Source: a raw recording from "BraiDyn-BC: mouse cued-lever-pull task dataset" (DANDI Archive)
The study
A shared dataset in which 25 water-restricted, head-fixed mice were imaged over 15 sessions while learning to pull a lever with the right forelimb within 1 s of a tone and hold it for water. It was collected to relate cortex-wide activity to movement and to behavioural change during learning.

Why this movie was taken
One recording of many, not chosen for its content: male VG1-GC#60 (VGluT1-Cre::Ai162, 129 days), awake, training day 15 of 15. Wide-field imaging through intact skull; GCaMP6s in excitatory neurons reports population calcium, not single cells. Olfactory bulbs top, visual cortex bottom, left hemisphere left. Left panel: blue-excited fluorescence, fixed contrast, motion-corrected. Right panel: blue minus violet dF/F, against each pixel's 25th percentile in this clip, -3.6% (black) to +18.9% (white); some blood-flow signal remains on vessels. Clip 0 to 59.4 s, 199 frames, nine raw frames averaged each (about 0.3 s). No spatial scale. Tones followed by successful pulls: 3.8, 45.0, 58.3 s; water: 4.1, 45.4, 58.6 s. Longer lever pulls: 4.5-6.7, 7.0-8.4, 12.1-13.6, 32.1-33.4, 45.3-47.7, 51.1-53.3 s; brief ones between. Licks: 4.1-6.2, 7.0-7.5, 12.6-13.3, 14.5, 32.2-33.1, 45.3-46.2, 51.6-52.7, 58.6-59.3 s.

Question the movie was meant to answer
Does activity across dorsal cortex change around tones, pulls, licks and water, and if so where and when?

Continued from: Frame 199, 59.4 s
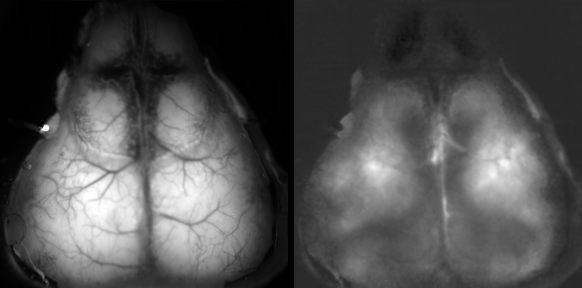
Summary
The dorsal cortex of this trained mouse moved between two broad states, read through calcium in its excitatory neurons. In the movement-like state, frontal-motor and somatosensory cortex rose together on both sides. It accompanied the cued trials (4.5, 45.3-45.9, 58.8-59.4 s) and self-initiated long pulls (12.9, 32.1-33.3, 51.3-52.8 s). Brief pulls without licks gave smaller, mainly somatosensory events with little frontal activity (19.8, 24.0, 26.7, 29.4, 39.0, 40.5 s). Mean cortical signal followed recorded body movement closely (correlation 0.92 over 2 s bins). Its sources probably combine motor drive, limb and mouth feedback, and arousal. After pulls, frontal activity usually ended first, while medial somatosensory cortex, probably hindlimb and trunk, and often the olfactory bulbs stayed active (9.3, 15.6, 35.1 s).

In the quieter state, visual cortex fired brief events, often with retrosplenial cortex, as somatosensory cortex fell (24.9, 30.9, 36.6, 39.9, 42.9, 55.2 s). Visual activity followed body movement only weakly (0.29). It preceded some pulls but also occurred without any. Early spontaneous somatosensory activity (0.0 s) shows that the cortex was never simply waiting for cues. GCaMP6s decay blurs timing, and residual blood signal or motion probably affects midline vessels.

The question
Partly answered. Cortical activity clearly changes around pulls and licking, mainly in frontal-motor and somatosensory cortex of both hemispheres (4.5, 12.9, 33.3, 51.9, 59.4 s). Uncued pulls evoke a similar response, so tone and water are not required. Somatosensory activity continuing after licking (33.3, 47.1 s) shows that licking alone does not sustain it. In this mouse's rest session, pulls without licks also raised somatosensory cortex on both sides.

Tone and water effects cannot be isolated: tone, pull, lick and water fall within about 0.5 s, and there are only three cued trials. Lateral activity was rising before the 45.0 s tone, with no pull logged; before the 58.3 s tone the rise was too small and too close to call. The left forelimb focus also rose before the 12.1 s pull. No clean auditory response appeared. Midline vessel signal limits amplitude estimates there, strong foci reach the display ceiling, and one late session cannot show learning.

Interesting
1. The olfactory bulbs dip with licking and rebound after it. They were near reference late in licking (33.0, 46.2, 52.5, 59.4 s) and bright within 1-2 s of its end (8.4, 34.2, 48.0, 53.7 s). Without licks, in the rest session, they followed body movement more closely (0.81, against 0.43 here). Licking may alter sniffing, and so bulb input. Fairly sure of the pattern, unsure of the cause; they rose slightly at lick onset at 45.3 s. Test with nasal airflow and whisker video, then block the nostrils.

2. Filled visual events leave raised margins around a dimmer centre 0.3-0.6 s later (25.5, 31.2, 55.8 s), but at 21.9-23.1 s the margins were brighter from the start. Higher visual areas may outlast primary visual cortex and sometimes act alone; blood signal could deepen the centre. Fairly sure of the ring, unsure of its origin. Test with retinotopic mapping, eye tracking, darkness and a calcium-independent fluorophore.

3. The right hemisphere often matched or exceeded the left (5.1, 29.7, 33.3, 59.4 s) despite right-forelimb pulling, although the left forelimb focus led or was sustained at others (11.7, 19.8, 47.1 s). Left-limb bracing or whole-body posture could drive the right side. Moderately sure. Test with bilateral limb tracking, paw-force sensors and passive stimulation to map each limb.

